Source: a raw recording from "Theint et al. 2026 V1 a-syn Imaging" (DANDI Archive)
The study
Lewy body dementias involve alpha-synuclein aggregates in cortical neurons and impaired visual perception. The authors injected primary visual cortex (V1) of Thy1-jRGECO1a mice with alpha-synuclein pre-formed fibrils, which seed aggregates, or a control solution, and imaged the awake mice through a cranial window over the following months, at rest and during visual stimulation.

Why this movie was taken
It is one of many recordings made to compare neuronal activity between groups and over time. Mouse 123, awake and head-fixed before a black screen, 6 months after injection; the file does not say which injection. Two-photon imaging of upper-layer V1. The red calcium indicator jRGECO1a brightens in neurons and their processes when they fire; it does not report aggregates. Left: fluorescence, fixed contrast. Right: same field, rise above each pixel's 30th percentile in this clip (black 0%, white +79%), smoothed; faint flickering grain is photon noise. 150 frames, 0 to 59.6 s, 0.4 s apart, each averaging 4 raw frames taken at 10 Hz, so fast events are blurred. This is an excerpt (raw frames 1022-1621 of 3000). Pixels 1.1 µm. Rigidly aligned; motion in depth and bleaching are not corrected. No stimulus is given.

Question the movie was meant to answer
What spontaneous activity is there in this field, where and when does it occur, and is it shared between cells?

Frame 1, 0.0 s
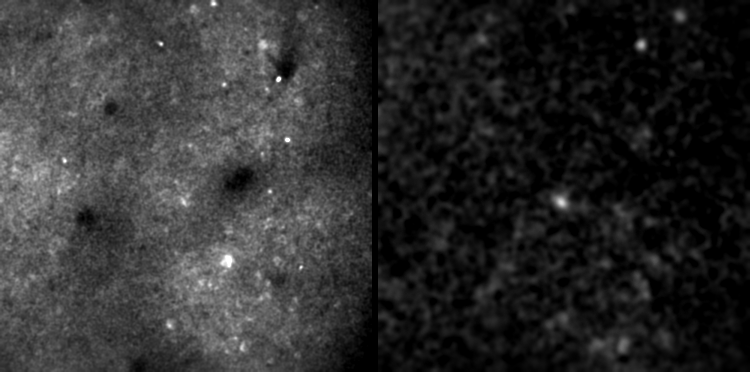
This is upper-layer visual cortex in an awake mouse: excitatory neurons, mostly pyramidal cells under the Thy1 promoter, embedded in a dense felt of dendrites and axons. When a neuron fires, calcium enters through voltage-gated channels, binds jRGECO1a and brightens it, then is pumped out. In other Thy1-jRGECO1a mice the signal of V1 neurons halves in 0.11 to 0.18 s after the last response peak [PMC6181368], so a signal that stays high over several frames here probably means continued spiking. The diffuse glow is mostly neuropil, and the dark patches within it are probably blood vessels, which lack the indicator. Small, sharp bright puncta could be indicator trapped in lysosomes, as reported for jRGECO1a [PMC4846379], or autofluorescent lipofuscin; brightness alone does not mean activity.

Without a stimulus, V1 still fires, driven by recurrent and thalamic input and perhaps by arousal or movement. The recording asks whether that firing is sparse and independent or shared. Seeded alpha-synuclein could alter this balance: in somatosensory cortex it raised spontaneous activity and synchrony [PMC8643497]. This animal's injection is unknown, however, and no aggregates are visible.

At this moment activity is sparse. One compact structure near the centre, about the size of a small soma, is well above its own baseline, with weaker rises at two spots near the upper vessel and a cluster near the lower edge. The brightest resting structure, below the central vessel, shows no clear rise, and most neuropil is quiet. One frame cannot tell whether these signals are starting or decaying.

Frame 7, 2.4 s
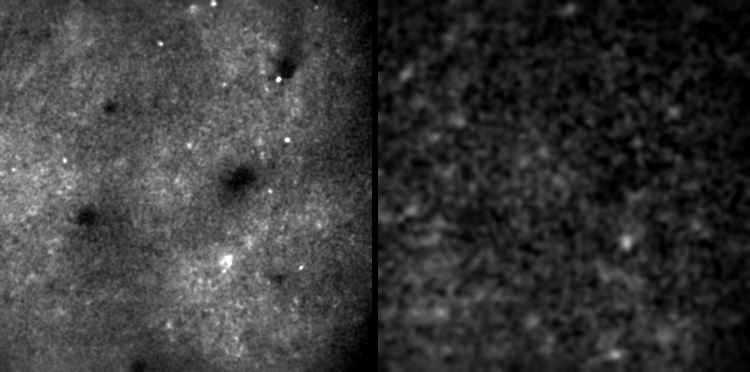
The active structures are firing in brief, staggered bursts, not as a group. The central structure was already past its peak: its calcium signal weakens by 0.4 s and is near background by 0.8 s, consistent with calcium clearance after a short burst of spikes. The lower-edge structure is instead still rising at first, peaks around 0.4 s and fades by 1.2 s, when nearly the whole field is quiet. Their offset peaks argue against one shared, synchronous drive for this pair.

By 2.4 s a different compact structure, below and to the right of the central vessel, has brightened, while neuropil brightens across the field, most toward the lower left. Its fluorescence climbs about 12% between 1.2 and 2.4 s, after a smaller, separate rise at 0.8 s. This is probably summed activity in many dendrites and axons, perhaps reflecting shared input: the brightest resting puncta do not brighten with it and the fixed tissue texture stays the same, so a change of focus is a poor explanation. Few cell bodies join in, so the input, if that is what it is, drives little local spiking.

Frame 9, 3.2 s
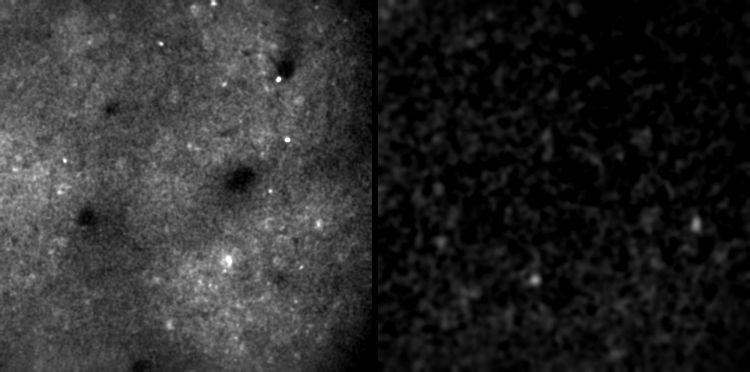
Single structures keep taking brief turns firing, while the diffuse neuropil rise subsides. The structure below and to the right of the central vessel has clearly weakened by 2.8 s and is gone by 3.2 s, so its calcium rise was short. At 2.8 s another brightens beside the left-hand vessel, and it too has faded by 3.2 s. Two others then stand out: a compact one toward the right edge, and one left of the brightest resting structure, which was already faintly raised at 2.8 s. Their overlap at 3.2 s is a single coincidence, too little to show shared input.

The neuropil signal falls across the field, most sharply between 2.8 and 3.2 s, from about 7% above baseline to 1%. The resting puncta keep their brightness and the fixed texture is unchanged, so calcium clearance after a short, widespread volley explains this better than tissue moving in depth. The right-hand structure's rise is then most likely firing too.

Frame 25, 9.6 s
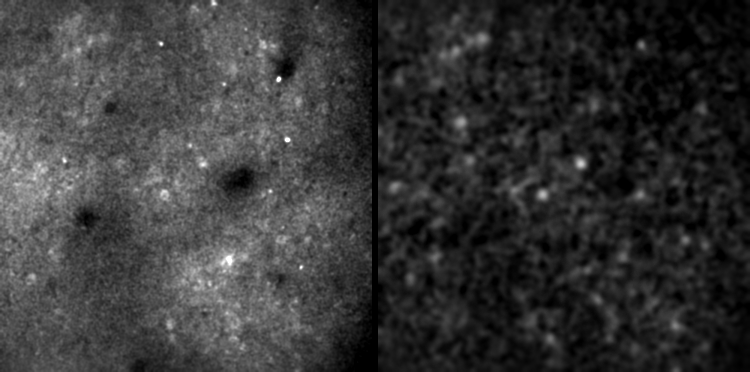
The neurons keep firing mostly in brief turns, but now sometimes several at once. At 4.0 s one structure right of the upper vessel and one toward the right edge rise together; by 4.4 s others beside the upper vessel join, including an elongated structure, probably a process or a cell cut obliquely, next to the resting punctum. Most of the upper-vessel signal has faded by 5.2 s. Local shared input could explain the grouping, as could branches of one neuron.

Durations differ. The structure toward the right edge stays high from 4.4 to 5.2 s and is weakly raised again at 6.4 s, and one near the centre-left is raised from 5.2 to about 7.2 s; both outlast the indicator's decay, so they are probably spiking repeatedly. One beyond the left-hand vessel fires sharply at 6.8 s. One near the lower edge rises from 6.4 s, is strongest at 7.6 to 8.0 s and is gone by 8.4 s. The strongest transient, left of the upper vessel at 8.4 s, stands almost alone; it dips, recovers partly at 9.2 s and is faint by 9.6 s.

By 9.6 s about nine scattered structures are moderately raised. One left of the central vessel, already at its peak at 9.2 s, looks ring-shaped, as expected for a soma whose nucleus excludes indicator. Neuropil rises too, to about 8% above baseline, while the resting puncta hold steady, so this co-activity probably reflects shared input.

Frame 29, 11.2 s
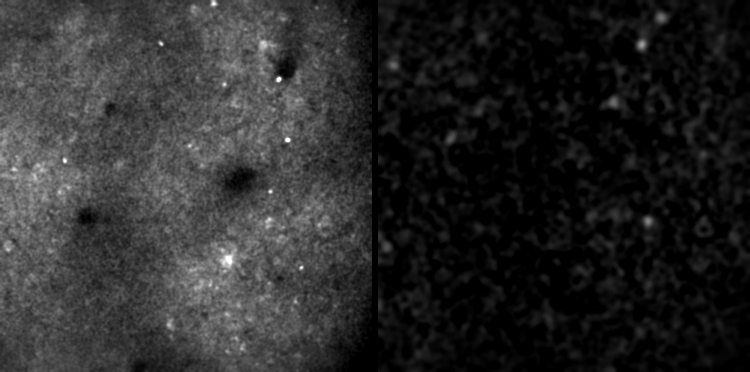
A set of neurons or their processes now fires together, the clearest shared activity so far. At 10.0 s about eleven structures are raised, spread over nearly 400 µm, with the strongest toward the right edge: two compact ones that rise sharply, a weaker one below them and an elongated one nearer the lower right corner. The brightest stays high at 10.4 s and is nearly gone by 10.8 s, while its neighbour is already fading at 10.4 s. Common input or local recurrent excitation could start such a group, with spike number or calcium load setting how long each signal lasts; the spread is too wide for branches of one cell.

A structure beside the small upper-left vessel, already raised at 9.6 s, also peaks at 10.0 s and is faint by 10.4 s. Neuropil is raised over the whole field at the same moment, by about 9%, and most in the lower right where the strongest cells are. Meanwhile the earlier pair left of the central vessel fades, so the volley recruits only some cells.

By 11.2 s neuropil is back near baseline, with a few scattered structures weakly raised. The ring left of the central vessel has vanished from the resting image too; since jRGECO1a is dim at low calcium, its return to rest is enough to hide it, and the fixed tissue texture shows no shift in focus.

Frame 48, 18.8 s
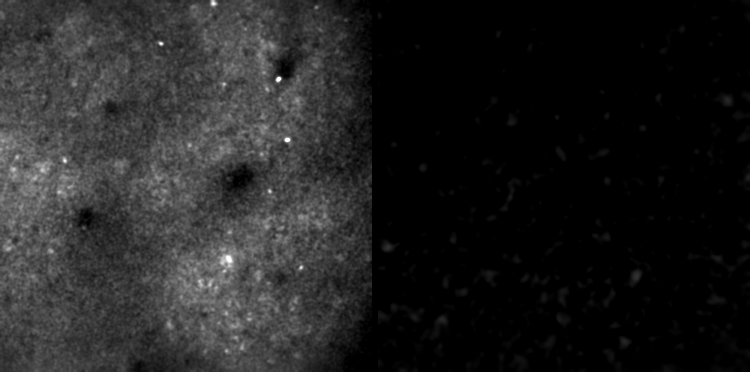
The network is sparse for most of this stretch, with single cells firing repeatedly and neuropil rising and falling in short waves. The clearest cell, left of the upper vessel, fires a strong burst at 12.8 to 13.2 s while almost everything else is silent, and lesser ones around 14.0 and 16.0 to 16.8 s, with near-silence at 12.4 and 15.2 s. A second cell, below and right of the central vessel, is weakly raised through much of 12.0 to 14.4 s. Others take single turns, including one below and left of the left-hand vessel at 13.2 to 14.0 s and one beside the small upper-left vessel at 14.8 s.

Neuropil rises across the field at 14.0 s and again at 16.0 to 16.4 s, by about 7% each time, with only a few compact structures standing above it. The resting puncta and fixed texture stay steady, so these are probably volleys of input reaching many processes, perhaps linked to arousal, that drive little local spiking. The second is over by 17.2 s, when the field is nearly silent.

At 18.0 s neuropil partly recovers and about six cells rise, the strongest at the left edge; right of the brightest resting structure another peaks at 18.4 s almost alone. All have faded by 18.8 s. The puncta keep their brightness then, so this is a real pause rather than lost focus, perhaps from withdrawal of drive or inhibition.

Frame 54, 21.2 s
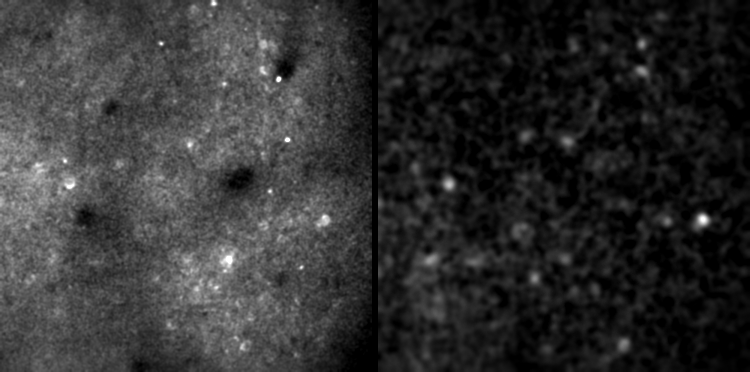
The network ends its quiet spell with a widespread co-activation of neurons, comparable in number to the one at 10.0 s but without its right-edge focus. At 21.2 s seven to ten compact structures are up together: strongly toward the right edge and above the left-hand vessel, more weakly beside the upper and central vessels, at the lower left and near the lower edge. Several look like small rings in one image or the other, as expected for somata. They lie up to about 300 µm apart, too scattered to be branches of one cell, so shared thalamic, recurrent or arousal-related drive is likely. Because 0.4 s covers many synaptic steps, they need not have fired at once.

Neuropil rises only modestly, to about 5% above baseline and mainly at the lower left. That is slightly less than the diffuse rise at 16.4 s, yet it accompanies several times as many active cells. The vessels and resting puncta barely change from 20.8 s, so depth motion is a poor explanation.

Before this, firing is weak and scattered. The lower-edge structure is raised at 19.2 and 19.6 s, and one beside the upper vessel at 20.4 s; both are up again at 21.2 s, suggesting repeated bursts.

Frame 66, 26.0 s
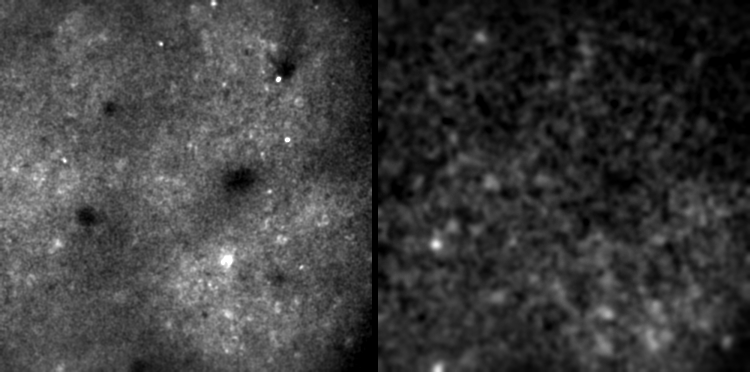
The shared burst ends quickly and the network falls quiet for about two to three seconds before activity returns in a different form. By 22.0 s nearly all the co-active neurons have lost their signal, including the strong ones toward the right edge and above the left-hand vessel; only the structure beside the upper vessel stays clearly raised. From 22.8 to 24.4 s almost nothing fires. A lull after a shared volley could reflect inhibition, spike adaptation or simply loss of drive.

Single cells resume first: one at the right edge at 24.8 s, then at 25.2 s a ring-shaped soma below and right of the central vessel, which fires strongly and is faint by 26.0 s. Neuropil then brightens across the field to about 12% above baseline, its largest rise so far, most in the lower half, with compact rises below and left of the left-hand vessel and at the lower edge. The resting puncta do not brighten with it and the fixed texture is unchanged, so this is probably incoming and local activity summed over many processes rather than a change of focus.

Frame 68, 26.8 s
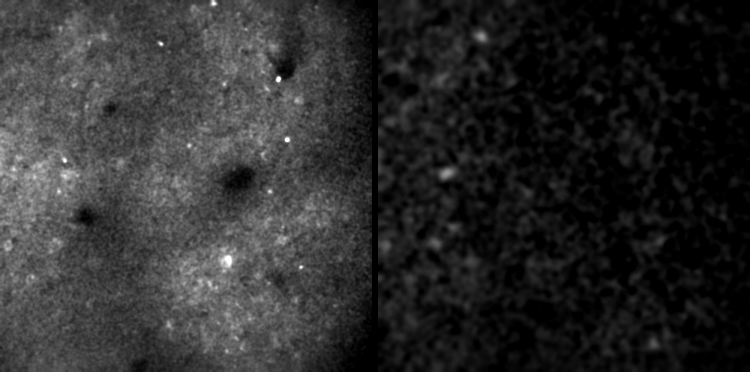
The neuropil signal subsides while single neurons or processes keep taking brief, staggered turns. The diffuse rise is still strong at 26.4 s, though already weaker on the lower right, and falls to a few percent above baseline by 26.8 s, so the summed activity lasted about 0.8 s.

The structure below and left of the left-hand vessel stays high through 26.4 s, as the lower-edge one fades, then drops sharply. A compact structure toward the lower right peaks at 26.4 s and is faint 0.4 s later, when another, above the left-hand vessel, rises. The structure at the upper left remains moderately raised throughout, suggesting continued spiking. These offsets argue for separate bursts rather than one volley.

At 26.8 s the resting puncta and fixed tissue texture match the rest of the recording closely, so the neuropil's fall is best read as calcium clearing once shared input ended.

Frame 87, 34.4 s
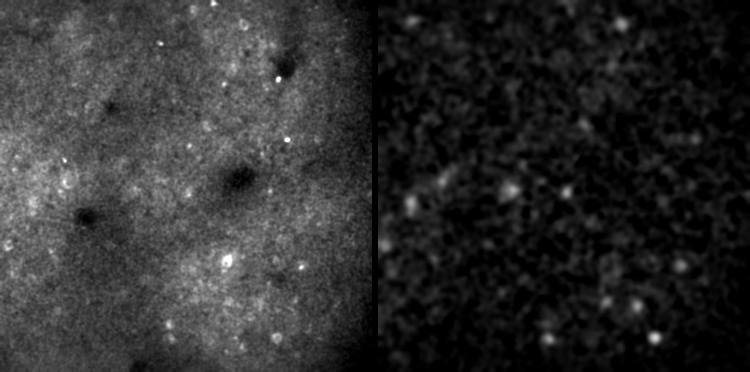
The network goes back to sparse, staggered firing, then ends in another scattered co-activation. A structure just left of the upper vessel builds from 27.2 s to a strong peak at 28.0 s, drops by 28.4 s and rises again at 29.2 s, when almost everything else is silent; these are two separate bursts. One near the lower edge is raised at 28.8 s and, for longer, from 30.4 to 31.6 s, suggesting repeated spiking. Neuropil rises faintly across the field at 30.0 to 30.4 s, with compact structures beyond the left-hand vessel and near the right edge standing out, and is back to baseline by 30.8 s. After that single cells fire in turn, such as one right of the central vessel at 32.4 s and one left of the upper vessel at 32.8 s.

At 34.4 s about ten structures are raised together, around the left-hand and central vessels, near the top and in the lower right, most only moderately. Two, left of the central vessel and at the lower edge, were already raised at 32.0 s, and others near the top and beyond the left-hand vessel had risen by 34.0 s, so the group builds over at least 0.4 s. Their spread, up to about 350 µm, argues against one cell's branches and fits shared input, as at 21.2 s. The resting puncta and texture are stable, so movement in depth is unlikely to create these rises, but the group is only slightly larger than chance overlap could give.

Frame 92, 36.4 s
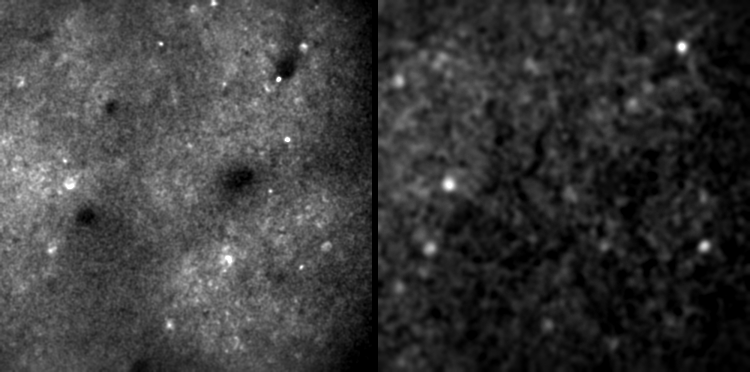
The network drops out of its scattered co-activation within 0.4 s, falls nearly silent, then produces a second shared event combining neuropil and single cells. By 34.8 s most of the co-active group has faded; the indicator's fast decay allows this once spiking stops. The left-edge structure alone peaks then. At 35.2 s one at the upper left and one right of the central vessel fire against a silent background, and by 36.0 s almost nothing is active.

At 36.4 s four separated structures rise strongly together: right of the upper vessel, above and below-left of the left-hand vessel, and toward the right edge. They lie too far apart, up to several hundred µm, for one cell. The upper-left one rises again, suggesting a second burst. Neuropil brightens too, by about 13% within 0.4 s and most at the upper left, consistent with a volley of shared input reaching many processes while few cells fire strongly. The resting puncta do not brighten with it and the tissue texture holds, so movement in depth is unlikely to explain the diffuse rise.

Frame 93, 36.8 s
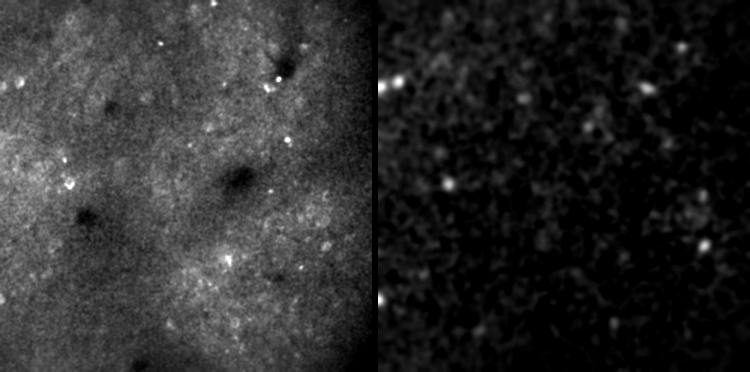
The volley breaks up within 0.4 s, and activity passes to a partly different set of neurons. Neuropil signal falls across the field. Of the four strongly co-active structures, the one below and left of the left-hand vessel is nearly gone and the one right of the upper vessel has roughly halved. The one above the left-hand vessel is only partly reduced, and the one toward the right edge holds its level, so spike number or calcium load probably differed among them.

Meanwhile the upper-left structure, only moderately raised before, brightens strongly alongside a neighbour at the left edge. Another left-edge structure, lower down, and the elongated structure beside the upper vessel, active earlier at 4.4 s, also rise. This late group could be recruited by the volley or firing independently. The fixed texture and bright puncta match the rest of the recording, so the handover is best read as a change in which cells are firing.

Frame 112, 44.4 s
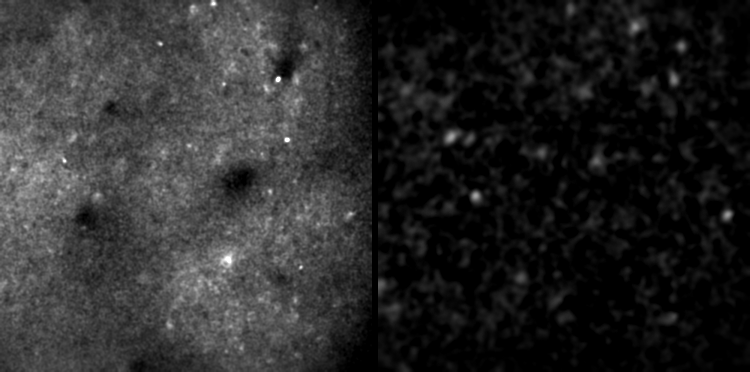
The network keeps recruiting neurons for over a second, then falls silent and reawakens abruptly. Between 37.2 and 38.0 s eight to eleven cells are active at once across some 400 µm, equal to the widest co-activation so far. The structure right of the upper vessel recovers to its earlier strength at 37.2 s, beside a strong new one at the top left; by 38.0 s others have taken over in the lower right and at the left edge, and neuropil is moderately raised, mainly on the left and upper side. Shared drive that lasts while its recipients change fits this. At 38.8 to 39.2 s a ring beside the earlier upper-left structure is raised. The structure toward the right edge fades by 38.4 s and is strong again at 39.2 s, suggesting a second burst.

At 40.8 to 41.2 s neuropil rises again, by about 8%, first most above the central vessel, while a ring-like soma left of that vessel stands out. From 42.0 to 43.2 s almost everything is silent and neuropil sits about 5% below its usual level, which fits withdrawal of shared drive or inhibition; only a right-edge cell flickers. The lower left-edge structure then rises at 43.2 s.

At 43.6 s neuropil jumps by about 13%, most at the upper left, as the cell right of the upper vessel fires strongly, and by 44.0 s about eight scattered cells are raised. By 44.4 s the volley is waning, with several cells near the left-hand and upper vessels and right edge still moderately raised. The resting puncta stay constant through these swings.

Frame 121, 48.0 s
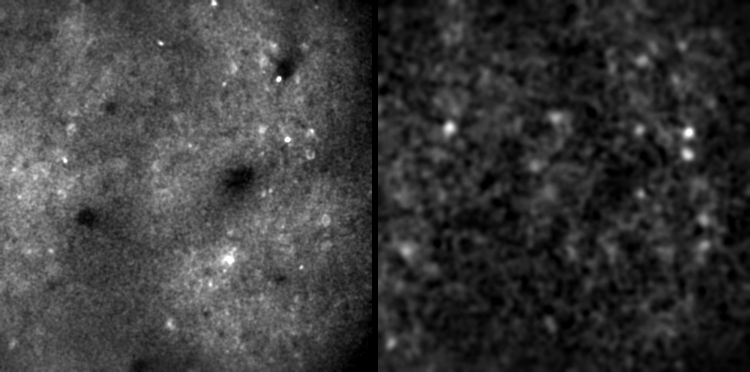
The network winds down to near silence over about 2.5 s, then returns with a broad neuropil rise and scattered co-firing. By 44.8 s the structures right of the left-hand vessel and at the right edge have faded, while one above the left-hand vessel lasts longer and is weakly raised again at 46.8 s. Small groups take turns in between: the upper left and lower half at 45.6 s, then the lower edge at 46.4 s.

By 48.0 s, having been very quiet at 47.2 s, neuropil rises across the field. Two adjacent structures between the upper and central vessels' right sides rise most, one ring-shaped like a soma, with weaker rises below them and at the lower left. Above the left-hand vessel, the bright structure sits about one cell diameter from the earlier one, so it is probably a neighbour. Shared input fits this spread, but the small upper-left vessel fades and the left-hand one becomes rounder, so a depth shift may contribute to the diffuse rise and newly sharp rings.

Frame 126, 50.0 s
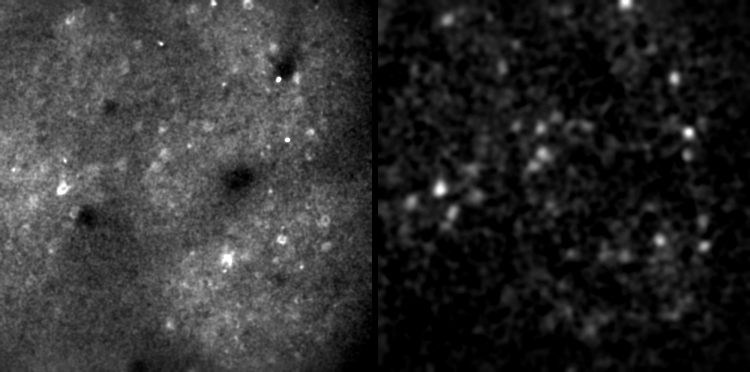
The network reaches its broadest activation so far, first as a diffuse volley and then as sustained firing in many neurons. Neuropil peaks at 48.4 s, about 13% above baseline. By 48.8 s about twenty cells are active at once across more than 400 µm, well beyond what independent firing would give, and some fifteen still are at 50.0 s, when neuropil has eased to about 4%. Shared drive, perhaps from a change in arousal or movement, is the likely cause. In darkness, though, excitatory V1 cells respond little to running itself [PMC5030095], and no behaviour is recorded.

The upper of the adjacent pair right of the central vessel stays strongly raised from 48.0 to 50.0 s, far too long for one brief transient, so it is probably spiking repeatedly. The structure toward the right edge fires most strongly at 48.4 s, dips at 49.2 s, recovers at 49.6 s and has dropped sharply 0.4 s later. Near the left-hand vessel, two structures rise together at 48.8 s, joined at 49.2 s by a brief pair at the left edge. One of the first two, ring-shaped like a soma, weakens at 49.6 s and rises strongly again at 50.0 s, suggesting a second burst. By then rings at the top edge and right of the brightest resting structure have also lit up.

The fixed texture differs most from the rest of the recording around 49.6 s, when faint puncta blur, so slight tissue movement may distort some individual rises; it cannot easily produce so many sharp, staggered ones.

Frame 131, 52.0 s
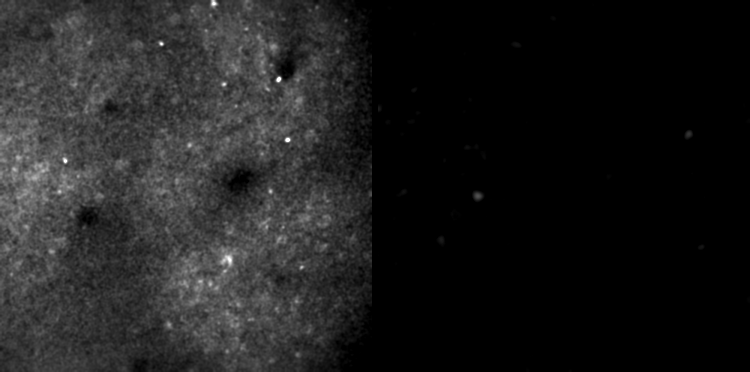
The network hands activity from one group of neurons to another for about a second, then falls almost completely silent. The ring-shaped soma above the left-hand vessel stays strongly raised until 50.4 s and weakens by 50.8 s. Structures right of and below the upper vessel meanwhile strengthen and peak around 50.8 s. The lower of these was already strong at 50.0 s and dipped before its peak, which suggests a second burst. At 51.2 s two close neighbours join it, as locally shared input would produce, while another structure just above and right of the left-hand vessel peaks.

By 52.0 s only that structure and the one below the upper vessel remain faintly raised. Neuropil has lost about a fifth of its fluorescence since 50.8 s and sits some 13% below its usual level, the lowest so far, and several ring-like somata vanish from the fluorescence image. The sharp puncta keep their full brightness and the fixed texture matches earlier quiet moments, so the tissue has not moved out of focus. Calcium has instead dropped throughout the felt of processes, and jRGECO1a, dim at low calcium, darkens with it. Withdrawal of shared drive, inhibition or adaptation after the preceding burst could cause this.

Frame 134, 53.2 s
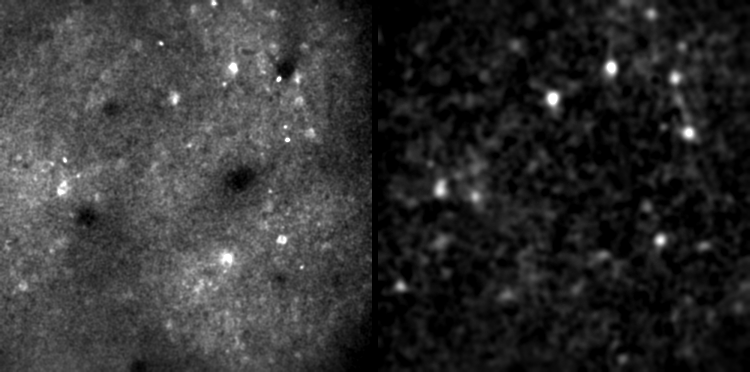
The network breaks its silence with one of its broader co-activations, building over about 0.8 s as different neurons join at different times. At 52.4 s only faint signals persist or begin, at the right edge and near the left-hand vessel. By 52.8 s about nine scattered cells are raised, strongest below the upper vessel and just above and right of the left-hand vessel; both had lingered from the previous burst, suggesting renewed spiking.

By 53.2 s the latter is already fading, while two structures left of the upper vessel climb from moderate to very strong and a ring-like soma below and right of the central vessel joins. The active cells lie up to about 400 µm apart. Shared drive spreading through recurrent connections could produce this sequence. A thin raised line and a fainter cell body lie between the structures right of and below the upper vessel; a dendrite may run there, but the two bodies have kept different time courses, so they are probably separate neurons.

Neuropil rises from about 9% below baseline at 52.4 s to 5% above, a large recovery given how low it had fallen. The bright puncta and texture stay near their usual state, so renewed input to many processes is the simplest explanation.

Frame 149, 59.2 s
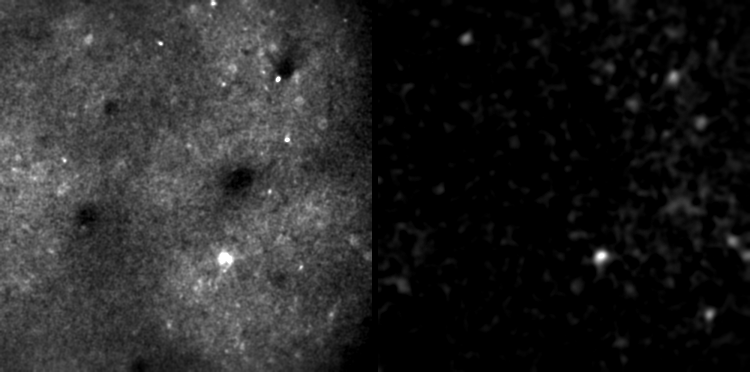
The broad co-activation thins slowly rather than collapsing, with about six to twelve cells active at most moments until 58 s, well above the level of the first three quarters of a minute. At 53.6 s a structure above the one right of the upper vessel joins, and it fires again from 54.8 to 55.6 s. By 54.4 s the two strong structures left of the upper vessel have nearly lost their signal. The one right of that vessel stays raised for over three seconds and peaks around 56.0 s, so it is probably spiking repeatedly, while the one below it fades out by 55.2 s.

The brightest resting structure now behaves like a firing cell. It rises at 54.4 s, more strongly from 56.0 to 56.8 s, falls back by 57.2 s and rises again by 59.2 s. The signal centres about 6 µm to one side of the resting bright spot, as expected if that spot is stored indicator in or against an active soma.

The upper of the two left-hand structures fires again from 57.2 s, peaking at 57.6 and 58.4 s, alongside a strong cell at the upper left at 57.6 s and others at the top edge and near the other vessels. Recurrence with changing partners suggests shared drive recruits variable subsets rather than one fixed ensemble. By 59.2 s the left side is almost silent and about five cells remain raised, with the resting puncta unchanged.

